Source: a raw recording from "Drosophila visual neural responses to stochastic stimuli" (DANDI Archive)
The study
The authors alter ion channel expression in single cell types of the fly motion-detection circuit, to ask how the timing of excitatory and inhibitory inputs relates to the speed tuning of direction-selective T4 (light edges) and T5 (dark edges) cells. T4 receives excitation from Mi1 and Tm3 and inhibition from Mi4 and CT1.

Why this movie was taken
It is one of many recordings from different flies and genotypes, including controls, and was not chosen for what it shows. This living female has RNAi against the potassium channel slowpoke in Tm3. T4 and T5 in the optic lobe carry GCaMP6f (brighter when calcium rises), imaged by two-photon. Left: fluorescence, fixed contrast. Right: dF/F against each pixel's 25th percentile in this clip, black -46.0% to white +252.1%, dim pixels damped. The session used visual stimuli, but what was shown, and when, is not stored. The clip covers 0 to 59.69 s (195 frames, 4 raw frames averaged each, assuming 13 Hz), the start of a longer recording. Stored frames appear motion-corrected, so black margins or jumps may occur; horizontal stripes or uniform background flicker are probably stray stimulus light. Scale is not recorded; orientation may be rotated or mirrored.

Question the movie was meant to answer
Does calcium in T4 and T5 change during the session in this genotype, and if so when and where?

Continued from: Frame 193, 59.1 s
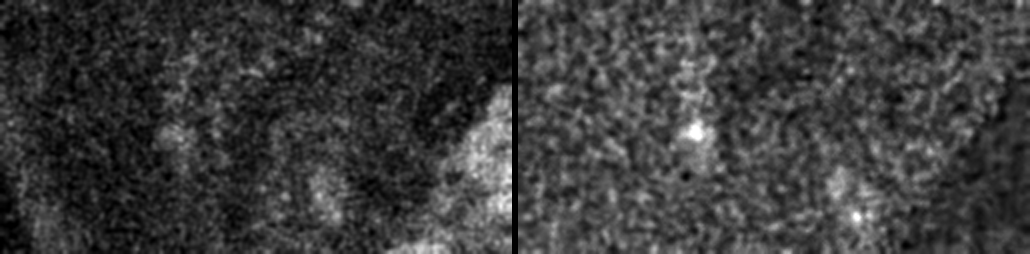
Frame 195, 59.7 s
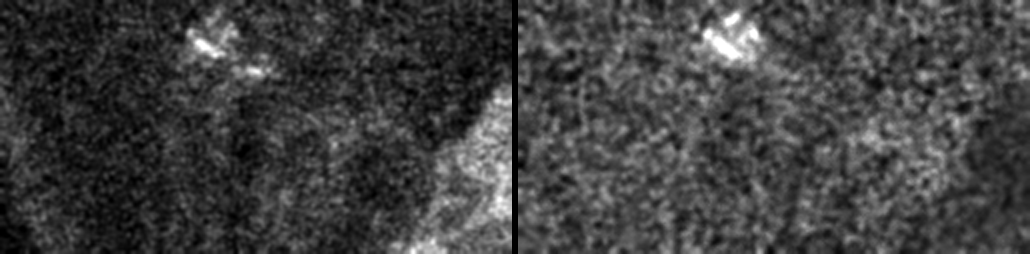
T4 and/or T5 neurons carry the response along both bands as a travelling wave. By 59.4 s the strong clump in the band farther from the wedge has faded, while calcium rises in arbors farther along, where the faint tail had pointed. At 59.7 s a branched group farther still reaches the top of the dF/F range, and a small spot at the neighbouring bend of the inner band rises with it, weakly in dF/F because it is already bright at rest. The nearer band's compact patch also advances at 59.4 s, then sinks to weak haze.

Direction and strips are those of the first wave, and the bend spot also rose during that wave, so the same columns answer the same way about 48 s later. The display light is still rising, so the cause is probably a light edge acting mainly through T4. Each site left behind dims within about 0.3 s. The clip ends with the last group active, so its decay is unseen. Calcium thus changes in repeated, brief waves after Tm3 knockdown, but any effect on speed tuning needs controls and stimulus timing.

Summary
T4 and T5 neurons compare excitation and inhibition from neighbouring points in visual space, so a moving edge should recruit their columns in turn. In this fly calcium stays near baseline until about 10 s, then passes along two bands of neuropil in brief waves starting near 10.2, 22.8, 33.8, 46.2 and 58.5 s; the last is still active at 59.7 s. Each site is active for about 0.3 to 0.6 s. Diffuse light, probably from the display, explains the timing: it rises at about 8 to 14, 32.5 to 38 and from 56.5 s, and falls at about 20.5 to 28 and 43.5 to 52 s. Every wave comes during one of these changes, and the cells are silent in steady light or dark. The waves at 10.2, 22.8 and 58.5 s run one way, those at 33.8 and 46.2 s the opposite way. Probably light edges (T4) and dark edges (T5) sweep the eye, reversing direction after each pair. Two slower, stationary responses, at 24.6 to 27.7 and 48.6 to 51.4 s, follow the two falling-light waves.

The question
Yes, calcium clearly changes, in repeated brief waves through both bands. The frames at 0.0, 12.9 and 33.2 s show rest, 46.5 s a weak onset and 59.7 s a strong response. The strips used depend on direction: mainly the outer pair for the first direction, the inner pair for the reverse. This fits the four lobula plate layers, each receiving T4 and T5 axons with one preferred direction (PMC5582866), but no marker names the layers. T4 and T5 can be told apart only indirectly, by whether the light is rising or falling. The wedge gives no convincing response apart from one spot near 12.3 s. Two other flies with the same knockdown and two Mi1-driver controls show the same light cycle and waves at nearly the same times, so the waves themselves are not an effect of slowpoke loss in Tm3. No matched Tm3 control was examined, so a change in speed tuning or timing cannot be judged.

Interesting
1. The waves are locked to the display light, with a rise about every 24 s and direction reversing between cycles. Confidence is high that a shared stimulus drives them, because five flies agree, and moderate that it is moving edges. The stored stimulus file, or imaging in darkness, would settle this.

2. Opposite directions activate adjacent strips, and light and dark changes reuse the same strips. Confidence is high for the strips, moderate for calling them lobula plate layers. Drivers for single T4 or T5 subtypes with a neuropil stain, plus tests in four directions, would check this.

3. Rising-light waves recruit more arbors than falling-light waves (about 23% against 10 and 18% of the central field). The same order holds in all four other flies, including both controls, so it is probably not due to the knockdown. Contrast-matched light and dark edges would test whether T4 simply responds more than T5 here.

4. The two slow responses outlast the waves, do not travel and end as darkening finishes. They could be late T5 drive or a less direction-selective input. One control shows activity at similar times, so slowpoke loss is not needed to explain them. Confidence is moderate that they are real, low for the cause; a calcium-independent fluorophore and matched controls would help.

